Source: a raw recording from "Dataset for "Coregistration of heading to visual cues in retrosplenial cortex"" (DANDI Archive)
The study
The authors image calcium activity in posterior dysgranular retrosplenial cortex of awake, head-fixed mice in a round, air-floated chamber with visual cues on its wall, to ask how this cortex aligns the sense of heading with visual landmarks.

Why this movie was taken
It is one of many recordings made as heading relative to the wall changes. Here a motor turns the wall and floor around male mouse SKKS081; the wall has one black cue on a noise pattern. This is the first rotation block, lit according to the protocol. Excitatory neurons express GCaMP6s (Emx1-Cre; TITL-GCaMP6s), brighter when calcium rises with firing. Left: two-photon fluorescence. Right: dF/F against each pixel's 25th percentile in this clip, black -18.0%, white +157.8%. Heading starts at 103 degrees; full turns end at 10.7, 23.0, 36.1 and 49.1 s. Cue position is not recorded. 150 frames, 0.4 s apart, 0 to 59.6 s at the paper's 10 frames/s (the file states about 20). Each averages 4 raw frames; 2.18 µm per pixel, about 785 µm per panel. Sideways motion was corrected; focus shifts, which can change the whole field suddenly, and bleaching were not. The clip was not chosen for its content and may be uneventful.

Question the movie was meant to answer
Does activity of individual cells vary with heading relative to the chamber, and does any pattern repeat across turns?

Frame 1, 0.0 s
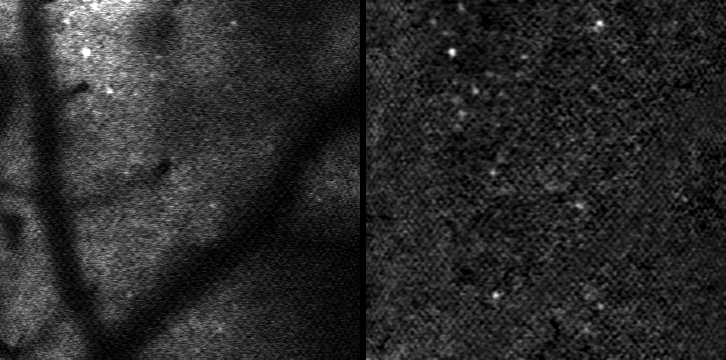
Dysgranular retrosplenial cortex receives visual input and heading signals related to the head-direction network, so its excitatory neurons are well placed to tie an internal sense of direction to landmarks. In other work, some of these cells fire over a restricted range of headings. Here the mouse's head stays fixed while a motor turns the wall and floor, so visual motion and the passing cue change without the normal vestibular signal of a head turn. If a cell follows heading relative to the chamber, it should brighten at a similar heading on each turn. Arousal, locomotion or whisker contact could also drive firing, but without that repeat.

At the starting heading of 103 degrees, activity is sparse. A few compact, soma-sized spots stand well above their own baselines, scattered through the wedge of cortex between two large vessels and just beyond it, while most of the tissue sits near baseline. Blood absorbs light, so the vessels shadow the neurons below them and hide part of the population. GCaMP6s decays over roughly a second or more, so these cells probably fired just before or during this frame. One frame cannot separate heading tuning from spontaneous firing; recurrence across turns is the test.

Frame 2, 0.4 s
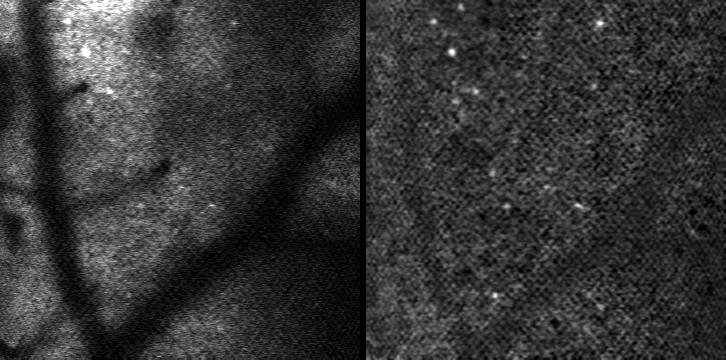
The active set has barely turned over: the same sparse group of neurons still carries most of the single-cell calcium signal. The brightest cell, beside the long vessel, stays high, as do one across the wedge and one near where the vessels converge. A slow sensor would hold a signal this long even if firing had stopped, so persistence over 0.4 s does not show continued spiking. Heading has changed by only about 12 degrees, which is narrow compared with the tuning described for many heading cells.

Beneath these cells, fluorescence has already risen by about 16% across the whole field. That fits the start of a shared neuropil response, perhaps to the onset of visual motion or to arousal, though a change in focus or in light collection could look similar. A small cell near the top of the wedge is clearer than before, and two faint spots have appeared in the middle of the wedge. These may be cells beginning to fire, but they are close to the noise and need to last to count.

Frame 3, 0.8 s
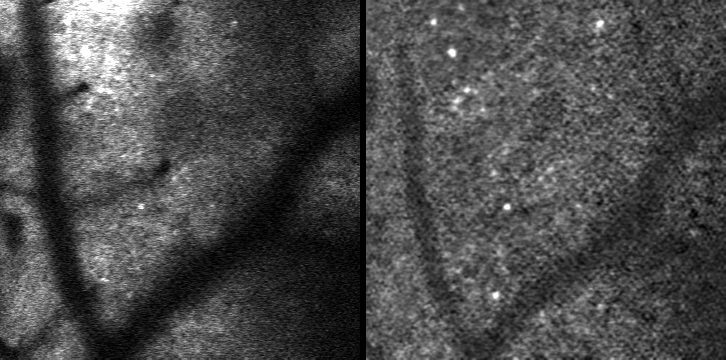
A calcium signal now rises through the whole tissue as well as in single cells. Fluorescence is about 40% above the first frame, in nearly the same proportion in the wedge, across both vessels and even in the stray light over the vessels, which look dark in dF/F only because dim areas are damped. So broad a rise fits neuropil, the mesh of GCaMP6s-filled dendrites and axons, perhaps driven by visual motion or arousal. A change in focus or in collected light could also do it.

Against this, one neuron in the lower middle of the wedge goes from faint to among the brightest, which probably reflects a fresh burst of spikes. A small group beside the left vessel also strengthens, while the brightest cells seen earlier stay high. A short, elongated spot toward the other vessel nearly vanishes within 0.4 s, fast for GCaMP6s decay, so a process may have slipped out of focus.

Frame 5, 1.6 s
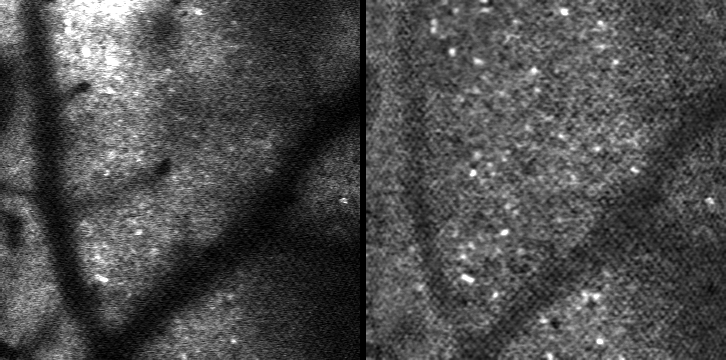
The field-wide calcium rise reaches its peak at 1.2 s, close to 50% above the first frame, and roughly twice as many spots are now bright as at 0.8 s. At 1.2 s several soma-sized spots join in the upper wedge and last to 1.6 s, as GCaMP6s signals from newly firing cells would. By then more have appeared low in the wedge, including a bright, elongated one, and in the cortex across the right-hand vessel. A shared drive, such as the start of visual motion or arousal, would recruit many cells like this.

The losses fit firing less well. The bright lower-middle neuron fades by 1.2 s and is gone by 1.6 s, quick for this slow sensor, while a separate spot just below it takes over. Some bright spots now have dark neighbours, and the fine tissue texture of the first two frames matches the later plane poorly. A small focal change probably contributes, so that neuron's appearance as a fresh burst is less secure.

Heading has moved only about 24 degrees, so this turnover is not yet evidence of heading tuning.

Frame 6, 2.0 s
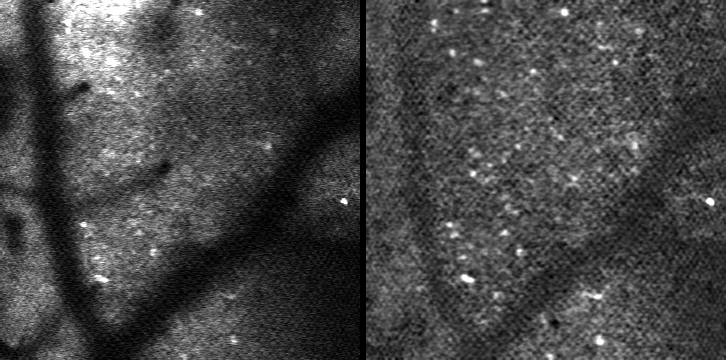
A neuron across the right-hand vessel probably fires a burst now: its GCaMP6s signal, already raised at 1.6 s, climbs within 0.4 s to among the brightest in the field. Two compact cells in the lower wedge, one beside the left vessel and one farther in, also brighten, while the elongated bright spot below them holds.

The upper-wedge cells that joined at 1.2 s stay lit in the same places, which makes lasting calcium signals there more likely than a passing shift of focus. Stability is poorer near the right vessel: a sharp spot at its edge vanishes while a broader patch strengthens just above it. That swap is quick for GCaMP6s decay, so tissue movement probably still contributes there.

Neighbours change in different directions, so a uniform arousal response does not explain this interval. Heading has moved perhaps 50 to 60 degrees since the start, and whether these cells recur there remains untested.

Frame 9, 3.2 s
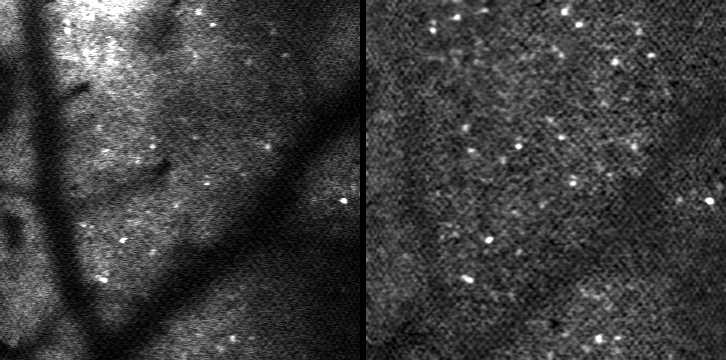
Calcium activity passes to a different set of neurons, with new cells mostly in the middle and upper right of the wedge. Their onsets are staggered: a faint mid-wedge cell brightens sharply by 2.4 s, peaks near 2.8 s and is still high at 3.2 s. A lower-wedge cell and one near the top appear only at 2.8 s, and both persist. A cell nearer the right vessel is still strengthening at 3.2 s. These graded, separate rises fit individual spike bursts reported by GCaMP6s better than one focus shift.

Meanwhile several upper-wedge cells fade through 2.4 to 3.2 s, and others lower down also dim, probably as calcium clears. The neuron across the right vessel stays high. Background dF/F keeps falling from its peak at 1.2 s, as it would if the early neuropil response were decaying, though focus could contribute.

Heading moves about 40 degrees, so sequential tuning is possible; later turns must test it.

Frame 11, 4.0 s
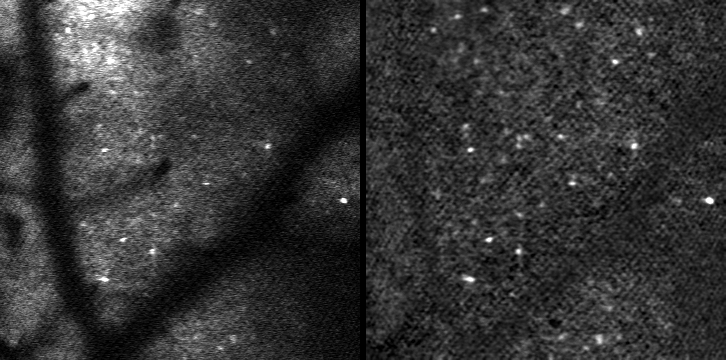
Three neurons in the wedge build up calcium while much of the earlier set fades. The cell nearer the right vessel keeps strengthening through 4.0 s. One toward the left vessel brightens by 3.6 s and stays high, and a faint lower-wedge cell becomes prominent by 4.0 s. These rises last across successive frames at fixed positions, as expected from GCaMP6s reporting separate spike bursts. The neuron across the right vessel is still high, which suggests repeated firing or slow calcium clearance.

The losses mostly fit calcium clearance. A bright mid-wedge cell loses about 40% of its signal by 3.6 s and half by 4.0 s, a graded fall rather than a disappearance. An upper-right cell dims at 3.6 s and then recovers in place, as a second burst would make it do, though a brief focus change could too. Two cells near the top and one below the right vessel also weaken.

Heading moves about 29 degrees here, still within the first turn, so heading tuning remains untested.

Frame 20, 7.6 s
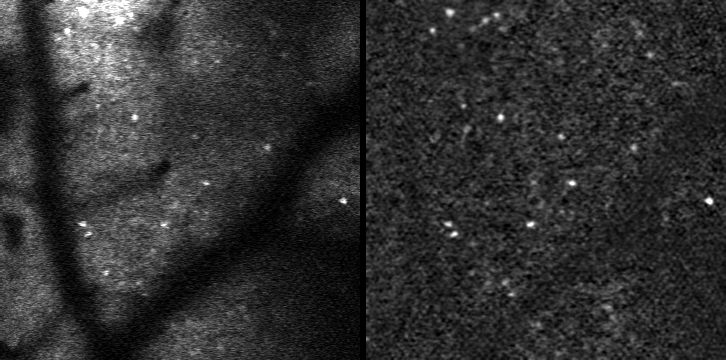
A pair of neurons beside the left vessel carries the strongest sustained calcium signal of this interval. One fires from 4.4 s, its neighbour joins at 5.2 s, and both stay lit through 7.6 s, the larger one dimming from 7.2 s. Closely timed bursts followed by slow GCaMP6s clearance would explain this, though two spots this close could share one process or contaminate each other. Higher in the wedge, other neurons switch on between 6.0 and 7.6 s. Two cells above them peak at 4.8 s and clear over about a second, and the neuron across the right vessel stays high.

A mid-wedge cell bright at 4.0 s fades step by step to baseline by about 6 s and then rises abruptly at 7.6 s. A gradual fall followed by a fast rise is the shape of one burst clearing and another beginning, so renewed firing is the simpler reading than a focal plane leaving and returning.

Heading moves about 134 degrees here. The pair's long signal spans roughly 250 degrees round to 6 degrees, broad for a tuned response, and the first turn is not yet complete.

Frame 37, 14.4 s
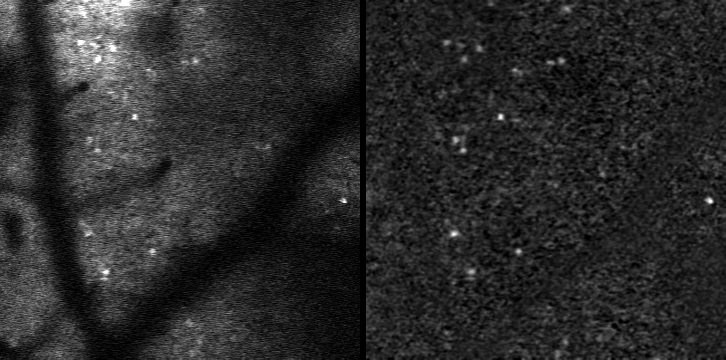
The neuron across the right vessel gives the first hint of recurrence. Its calcium signal, high since about 2 s, falls from 8.4 s, is weak from 9.6 to 11.6 s and is strong again by 12.8 s. It rises at 158 to 172 degrees, close to the 149 to 163 degrees of its first rise. Firing tied to heading is therefore possible, but one repeat is weak evidence.

The pair beside the left vessel outlasts earlier expectations: its lower member surges again at 8.0 s, both are bright at 10.0 s and weak by 12.0 s, and the lower one fires again at 12.4 and 14.4 s. Two cells in the left mid-wedge and one farther right are strong at 11.2 to 12.0 s. An upper-wedge group switches on at 12.4 to 12.8 s and then clears over about two seconds, consistent with bursts.

Many spots and the background rise together at 8.8 to 9.6 s, at headings of 36 to 64 degrees, including a small cell near the top beside the left vessel and one in the lower middle wedge. Each then fades gradually, which favours a shared burst of firing over a new focal plane. Two mid-wedge spots dim as close neighbours, some 20 µm away, brighten; graded fading suggests separate cells firing in turn.

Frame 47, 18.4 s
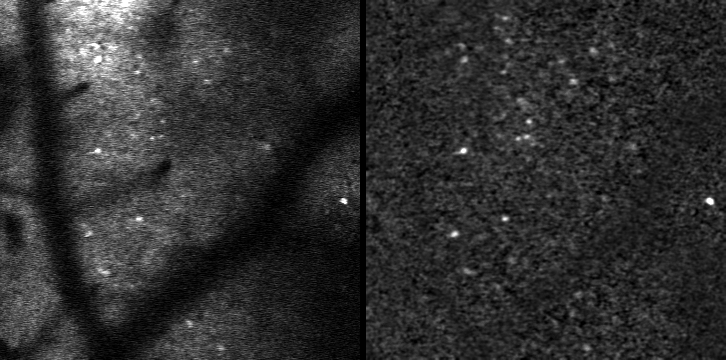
The neuron across the right vessel strengthens the case for recurrence. Its calcium signal stays high throughout and is strongest near 18.4 s, at a heading of about 345 degrees. It was also high over these headings in the first turn, though so broad a response could reflect slow arousal or locomotion as well as heading.

A lower-wedge cell near the left vessel now offers a narrower candidate. It fires from 14.8 s, peaks at 15.6 s and fades over about two seconds, as GCaMP6s clearance predicts. The peak, at 264 degrees, falls where the same cell lit weakly in the first turn, at 4.8 s and 261 degrees. Its left-hand neighbour, the lower member of the earlier pair, fires at 14.8 s, dims and fires again by 16.8 s, so it too is active over headings where it was lit before. A cluster below weakens, while another cell farther in appears by 17.2 s and lasts.

By 18.4 s several mid- and upper-wedge spots appear as others dim. The dimming cells fade over several frames, so staggered firing explains the exchange better than a focus shift.

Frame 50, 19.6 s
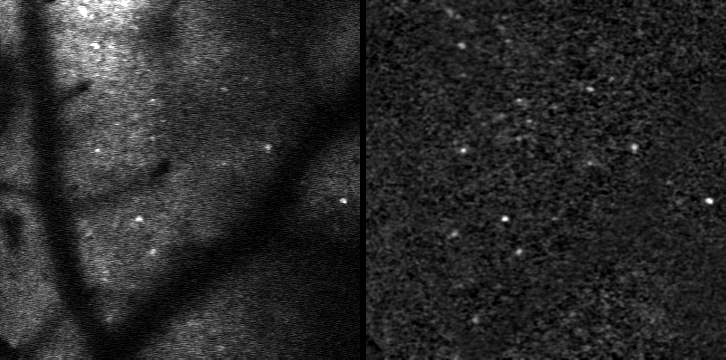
Firing probably shifts toward the right and lower parts of the wedge as several earlier calcium signals run down. One upper-right neuron switches on by 18.8 s, holds through 19.2 s and has dimmed by 19.6 s. In the lower wedge, another emerges at 19.2 s and strengthens, while a cell beside the right vessel, faint until then, brightens clearly at 19.6 s. These staggered onsets suggest separate spike bursts rather than a shared drive such as arousal.

Beside the left vessel, the lower-wedge cell peaks at 18.8 s and then fades, and the mid-wedge cell above it dims too, as expected when calcium clears. The upper-right onset is less secure, because a nearby spot is lost at the same step, so a focus change could be exchanging neighbours.

The neuron across the right vessel remains high about 70% of the way through the second turn, so any heading preference would be broad; sustained firing unrelated to heading remains possible.

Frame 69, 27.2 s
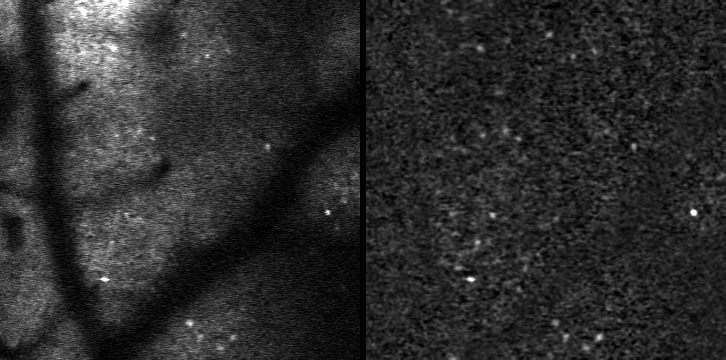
The neuron across the right vessel loses its strong calcium signal near the second turn's end, as it did around the first. It fades through 28 to 38 degrees by 20.8 s, much as it faded near 49 degrees at 9.2 s, and is undetectable from 22.0 to 24.8 s and only faintly back at 26.0 s. The repeated fall keeps heading tuning possible, but recovery is late: it is still weak 4.2 s after this turn, yet was strong about 2 s after the first. The bright cell across the vessel at 27.2 s is a separate neighbour, roughly 45 µm away.

Many spots rise together at 20.8 s, around 40 degrees, then fade gradually over one to two seconds, as bursts clearing from GCaMP6s would. Several are cells that also lit at 8.8 to 10.0 s, near the same headings in the first turn. They include the small cell near the top beside the left vessel and one in the lower middle wedge. Cells that light together at a matching heading favour a heading-related or view-related drive.

Near the vessels' junction, one cell is bright from 22.0 to 24.8 s, dims by 26.0 s and is bright again at 27.2 s, probably from renewed firing. A lower-wedge neuron fades by 21.6 s and returns at 25.6 s, and a small group below the right vessel becomes active.

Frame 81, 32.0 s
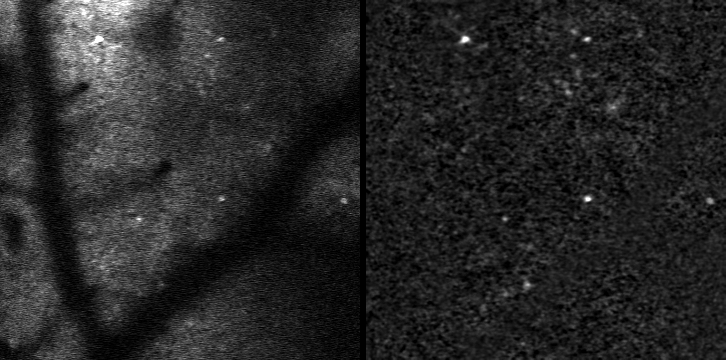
The neuron across the right vessel regains calcium signal in the third turn. It is lit from 27.6 to 32.0 s, headings of about 264 round to 8 degrees, and strongest near 31.2 s at 353 degrees, close to where it peaked in the second turn. That supports heading tuning, though the signal is weaker than before and dips at 29.2 to 29.6 s. A lower-wedge cell follows the same schedule, while a cell roughly 30 µm away lights meanwhile and fades by 31.2 s. Both rise and fall over several frames, so alternating bursts fit, and a small focal excursion is possible but not required.

An upper-wedge group switches on together at 28.4 to 28.8 s as the background lifts by about 6%. Its members then dim in place over about two seconds. Fast rise and slow decay is the signature of a shared burst of firing reported by GCaMP6s. The cell near the vessels' junction also dims gradually over about three seconds.

Toward the right vessel, a neuron switches on by 30.4 s and stays high through 32.0 s, probably a fresh burst. The bright neighbour across the right vessel runs down by 31.2 s, and the group below that vessel largely fades.

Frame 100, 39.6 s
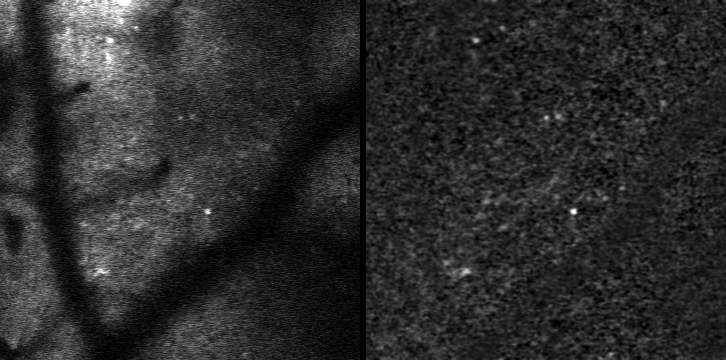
The neuron across the right vessel now argues against simple, narrow heading tuning. Its calcium signal is lost at 33.2 s and still scarcely visible at 34.4 s, yet it is bright from 34.8 to 37.6 s. That second bout covers headings of about 61 to 142 degrees, where it was weak around the first two turns' ends. By 38.4 s it has nearly gone again. Heading alone therefore does not set its firing.

In the lower wedge, close neighbours take turns. One cell has faded by 32.4 s as a neighbour about 30 µm away brightens and stays high to 34.0 s. Both show at 34.4 s, and the first becomes part of a very bright pair at 36.0 s, perhaps through a burst of spikes. The pair dims by 37.2 s and is almost undetectable by 38.4 s. Other spots in the upper wedge come and go through the interval while the tissue's fine texture stays steady, so staggered firing is likelier than movement of the focal plane.

A different cell toward the right vessel rises over 39.2 to 39.6 s, in place and in two steps, which fits a fresh burst.

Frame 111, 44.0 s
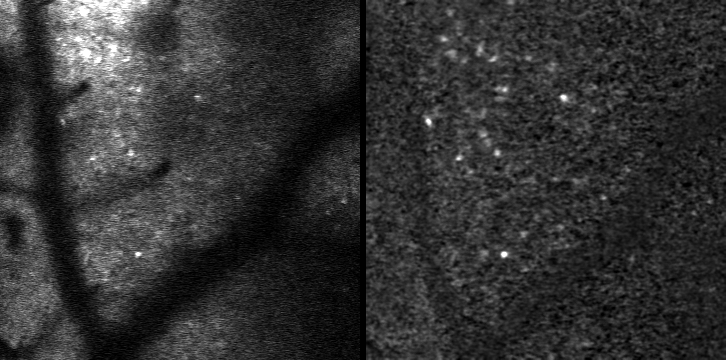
A field-wide calcium rise begins as this interval ends. Fluorescence climbs about 13% between 43.2 and 44.0 s, most in the upper left of the wedge and beside the left vessel and hardly at all across the right vessel. Several separated cells switch on with it. Uneven growth of this kind suggests a shared neuropil and cell response, perhaps to arousal or locomotion.

Before that, one neuron low in the wedge fires: it is faint at 41.6 s, bright by 42.0 s and still strong at 44.0 s. A pair closer to the left vessel strengthens at 40.4 s and fades over a second or more. Activity is sparse at 41.2 to 41.6 s, then separated cells light by 42.4 s. A mid-wedge cell bright from 42.0 s halves by 44.0 s, a graded clearance.

Some cells return at familiar headings. The lower-wedge cell that peaked near 261 and 264 degrees in turns one and two lights weakly at 40.8 to 41.6 s, 243 to 267 degrees. An upper-wedge cell lit at 28.4 s and 292 degrees is lit again from 42.4 s, at 293 degrees onward. The neuron across the right vessel shows only a weak signal at 41.2 to 42.4 s, 255 to 293 degrees, and is faint by 44.0 s, where it had been strong in earlier turns.

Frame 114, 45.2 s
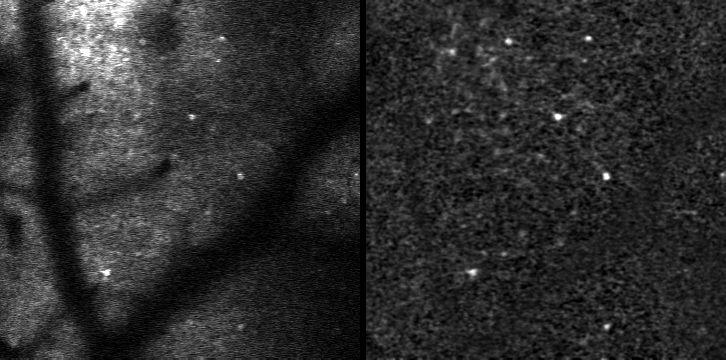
Activity passes to a new set of neurons as a field-wide calcium rise peaks at 44.4 s and then subsides. Fluorescence is about 18% above its 43.2 s level at the peak and nearly back by 45.2 s, with mid-wedge spots fading alongside it, as a brief shared response would. The low-wedge neuron dims stepwise from 44.4 s and is much weaker by 45.2 s, a graded fall that fits calcium clearance. Closer to the left vessel, another neuron builds from 44.8 s and stays bright. Toward the right vessel, one emerges at 44.4 s, is bright by 44.8 s and holds. Its neighbour about 45 µm away fades over three frames, which suggests two cells firing in turn.

A cell beside the right vessel goes from faint at 44.8 s to very bright at 45.2 s, as two others strengthen near the top of the wedge.

Heading advances about 22 degrees, to 72% of the fourth turn. A cell beside the right vessel also brightened near this point in the second turn, but it lies roughly 80 µm away and is a different cell.

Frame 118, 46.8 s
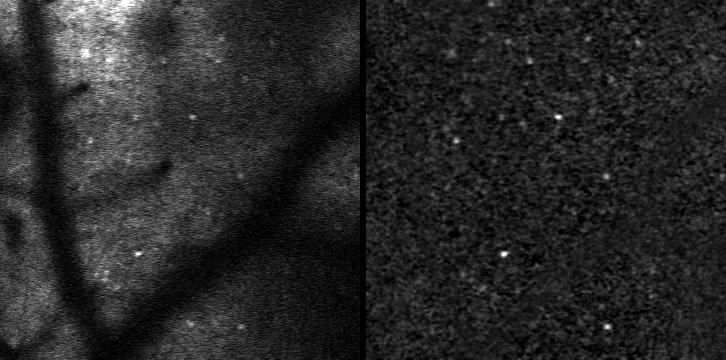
The neurons that lit around 45.2 s run down while one low in the wedge switches on. The cell beside the right vessel dims step by step to about half its peak by 46.8 s, and two cells near the top of the wedge fade gradually too. Such graded falls fit GCaMP6s clearance, making bursts more likely than refocusing for their earlier jump.

The low-wedge neuron, only faint at 45.6 s, is bright by 46.0 s and stays so. It is the cell that had just faded there, so a second burst within one turn weakens any narrow heading preference. A neighbour roughly 80 µm away, beside the left vessel, falls by about 40% at 45.6 s and then more slowly to baseline, as calcium would clear.

The cell toward the right vessel and one below that vessel stay bright throughout. Two other wedge spots appear only at 46.8 s and need to last. Heading advances about 34 degrees, to 82% of the fourth turn.

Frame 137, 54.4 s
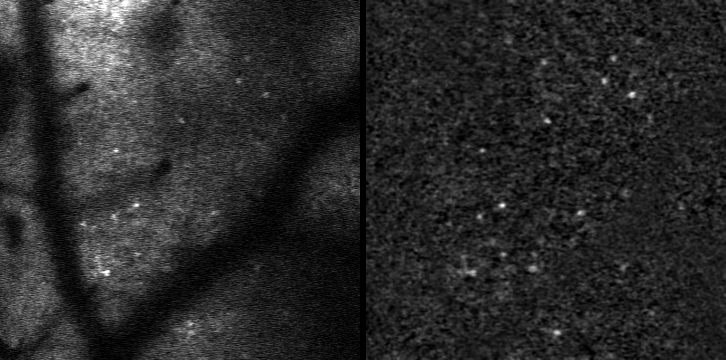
Firing passes from the lower wedge to the middle and upper right, with a quiet spell around the fourth turn's end. The low-wedge neuron stays bright to 48.4 s, supporting a second burst, and has run down by 49.2 s. A cell beside the left vessel, brightest at 48.0 s, fades over the same 1.2 s in steps, as calcium clearance predicts. Another cell farther up that vessel is lit at 46.8 to 47.2 s, dims gradually to 48.0 s and rises again by 49.2 s, which fits two bursts.

From 52.0 s a mid-wedge neuron is lit; it peaks near 53 s and stays bright at 54.4 s, while two upper-right cells persist, one strengthening steadily. These lasting GCaMP6s signals fit firing. Several other wedge spots appear only at 54.4 s and need to last.

Across the right vessel, no cell stays bright. At 54.4 s heading is about 265 degrees, where the neuron followed there had been lit in each of the first four turns, though more weakly each time after the second. Its absence now argues against stable tuning on its own, unless the neuron left focus.

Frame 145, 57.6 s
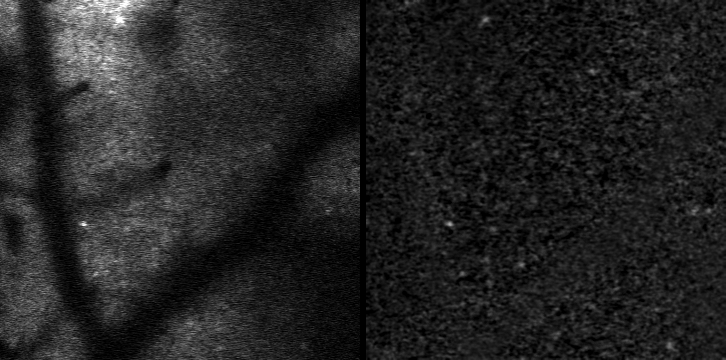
A neuron beside the left vessel, low in the wedge, probably fires a strong burst as most other activity runs down. Its GCaMP6s signal jumps from faint to the brightest in the field by 54.8 s, then declines gradually but remains visible at 57.6 s, as calcium clearance predicts. A cell nearby peaks with it and halves by 55.6 s, a slightly quicker but still graded fall.

The upper-right cells fade over about 1 to 2 s. Of the spots new at 54.4 s, the lower-wedge ones linger to about 55.6 s, and one nearer the right vessel has halved by 54.8 s. Cells below that vessel are active around 54.8 to 56.0 s, then fade, while a patch near the top persists from 56.4 s. The background also darkens, probably from lower neuropil activity or defocus.

Heading reaches about 3 degrees, 72% of the fifth turn, and only faint spots show across the right vessel, where strong signal appeared at this heading in the first two turns. Recurrence of that one neuron has therefore lapsed, which says nothing about cells elsewhere.

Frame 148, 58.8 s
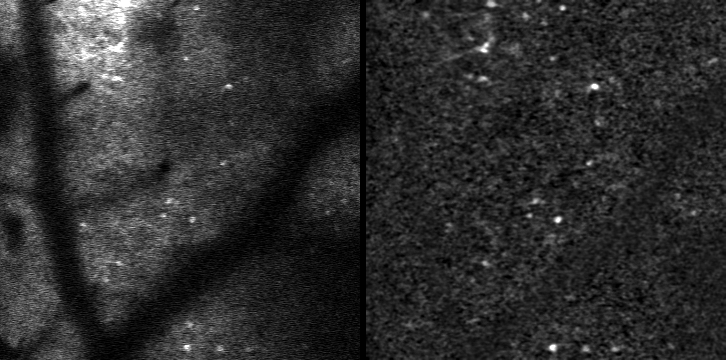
Calcium signal returns to many neurons almost at once, ending the quiet spell. Activity stays sparse at 58.0 s, then by 58.8 s separated cells are bright in the upper right and middle of the wedge and below the right vessel, and fluorescence across the field is up by about 15%. A shared drive such as arousal or locomotion could recruit them together.

Heading offers a second reason. At 58.8 s it is about 31 degrees, and several of these cells also lit together near this heading at 20.4 to 22.0 s in the second turn. They include the brightest mid-wedge cell, which rises within one or two frames, and the small cell near the top beside the left vessel. Return of the same cells suggests that the direction or the view of the wall helps to select them.

The upper-right cell and one near the top are already faint at 58.4 s and strengthen in place, which fits firing. The latter shows thin, branching processes at 58.8 s, probably dendrites filled with calcium or newly in focus. The burst beside the left vessel keeps fading as calcium clears.

Across the right vessel, the cell that brightens at 58.0 to 58.4 s is the neighbour that flared in turns three and four, not the neuron followed earlier.

